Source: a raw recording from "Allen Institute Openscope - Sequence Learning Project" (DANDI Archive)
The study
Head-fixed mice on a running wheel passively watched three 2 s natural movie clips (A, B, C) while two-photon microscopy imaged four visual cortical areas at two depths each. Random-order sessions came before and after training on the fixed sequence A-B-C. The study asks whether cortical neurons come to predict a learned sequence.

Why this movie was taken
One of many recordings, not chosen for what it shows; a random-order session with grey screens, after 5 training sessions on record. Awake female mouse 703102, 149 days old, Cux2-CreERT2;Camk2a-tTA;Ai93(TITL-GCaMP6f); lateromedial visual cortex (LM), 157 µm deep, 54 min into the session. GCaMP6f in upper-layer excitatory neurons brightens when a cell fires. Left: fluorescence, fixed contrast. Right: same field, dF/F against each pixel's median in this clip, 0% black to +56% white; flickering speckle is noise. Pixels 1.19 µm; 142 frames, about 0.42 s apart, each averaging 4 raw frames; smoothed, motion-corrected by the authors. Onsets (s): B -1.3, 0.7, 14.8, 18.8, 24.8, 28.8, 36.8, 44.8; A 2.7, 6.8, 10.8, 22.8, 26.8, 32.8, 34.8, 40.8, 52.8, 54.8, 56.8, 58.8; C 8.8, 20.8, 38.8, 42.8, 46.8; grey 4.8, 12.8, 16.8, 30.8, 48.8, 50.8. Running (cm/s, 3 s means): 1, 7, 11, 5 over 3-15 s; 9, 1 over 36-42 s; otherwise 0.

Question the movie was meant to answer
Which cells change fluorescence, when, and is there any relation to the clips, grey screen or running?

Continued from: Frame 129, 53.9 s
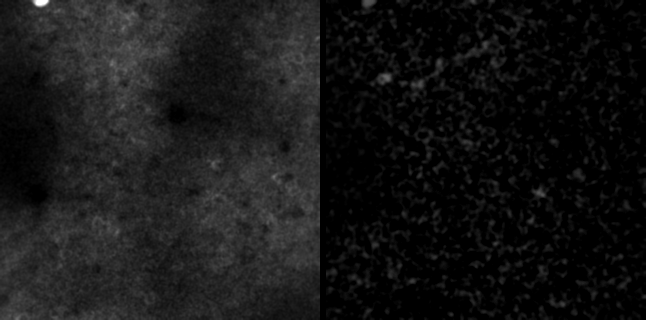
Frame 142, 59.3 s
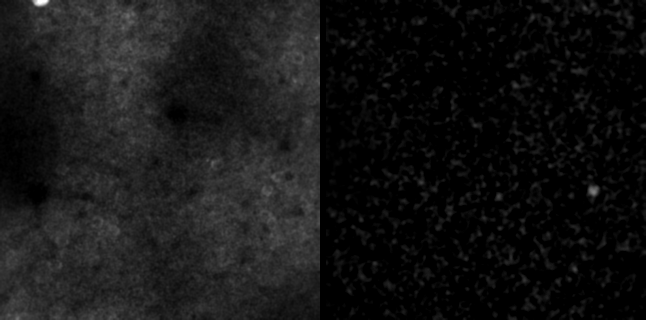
LM neurons fire in a similar order through back-to-back showings of A with the mouse still, so movie content, rather than running, best explains much of this activity. The early upper-left soma from 53.9 s brightens again at 55.5 s, 0.7 s into the next A. The mid-field soma that fired 0.6 s into the first A exceeds the dF/F range at the same moment, and is faint 0.8 s into the third. A far-edge pair accompanies it at 55.5 s, one of them the neuron that burst at 11.4 s.

At 57.2 s, 0.4 s into the third A, two sites near the far side return that were bright early in previous A showings.

Late A recruits other cells: the late upper-left soma of 12.2, 24.4 and 28.2 s is weak at 56.4 s and strong at 58.1 to 58.5 s, 1.3 to 1.7 s in. A smaller site near the top recurs in all three late-A samples, and the lower-left-edge soma fires at 56.4 s, as it did late in A at 36.2 s.

Reliability is limited: the early upper-left soma is silent 0.8 s into the third A, and the late one was silent in the first. Adaptation, fluctuating excitability or sampling phase could explain this. By 59.3 s, 0.5 s into the fourth A, only the wedge-shaped far-edge soma is clearly active.

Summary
Upper-layer LM neurons receive visual drive, and spikes admit calcium that GCaMP6f reports as brief somatic brightening. Activity was sparse, usually zero to two active sites per sample when still, and each clip recruited its own cells in order. Early B drove a far-edge pair with mid-field and lower-left cells (15.1, 18.9, 37.0 s), late B a top-edge cell (0.0, 2.1, 16.0, 38.3, 46.3 s), and the end of B a mid- and lower-field group (2.9, 16.8, 21.0, 26.9, 30.7, 39.1, 47.1 s). An upper-left soma fired in mid C, and A passed from early cells through a mid-field soma (7.6, 11.4, 35.3, 53.4, 55.5 s) to a late upper-left one (12.2, 24.4, 28.2, 58.5 s). More cells fired during the two runs, with a synchronous volley 0.2 s into B (37.0 s). Grey was mostly quiet, apart from one very strong burst from 49.6 s. Cells lost signal as abruptly when the mouse was still as when it ran, so focal shift is needed only as a caution for weak sites.

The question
Largely answered for clips, partly for running and grey. The mid-C soma fired in all five Cs, 0.5–1.6 s in. A lower-field soma fired around the end of all eight Bs, whatever came next. The mid-field A soma rose in ten of the eleven full A showings, and the top-edge cell in six of eight Bs. Activity patterns correlated between showings of the same clip (mean 0.34) but not between different stimuli (about 0). Running is not required, but more sites were active during it: about 5 against 1.6 per sample in A and 10 against 1.5 in B. Two bouts, possible slight focal change and clip order leave cause unresolved. Grey reduces firing except in the brightest cell. Cells respond after different preceding clips, and one session cannot test learned prediction.

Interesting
1. After bursts, dendrites lost signal before somata (11.8, 15.6, 37.4, 50.9 s). Thin branches may clear calcium faster. The order is fairly certain, but the mechanism is not, since a dim dendrite may simply reach noise sooner. Fast volumetric imaging with somatic recording would separate these.

2. The four-cell B-onset volley was largest while running, but the same cells also rose together at 15.1 s, as running ended, and fired together at a B onset in a recording of this field a week earlier with the mouse still. Running may therefore raise gain without being needed for synchrony. Confidence is low. Many B onsets, sorted by speed and pupil size with axial position tracked, would test it; disinhibition through VIP cells is one candidate, but is disputed during visual stimulation (PMC5030095, PMC5946730).

3. The brightest soma began every clear rise in grey or at its end (6.7, 32.8, 49.6 s). It did so again in a recording the day before, and was quiet in a training recording without grey. It may be released when pattern disappears, or follow slow arousal changes in grey. The link is fairly clear, the mechanism a guess, and several greys gave little or nothing. Its slow decline may reflect prolonged spiking or abundant sensor. Varying grey duration and luminance while tracking the pupil would distinguish these.

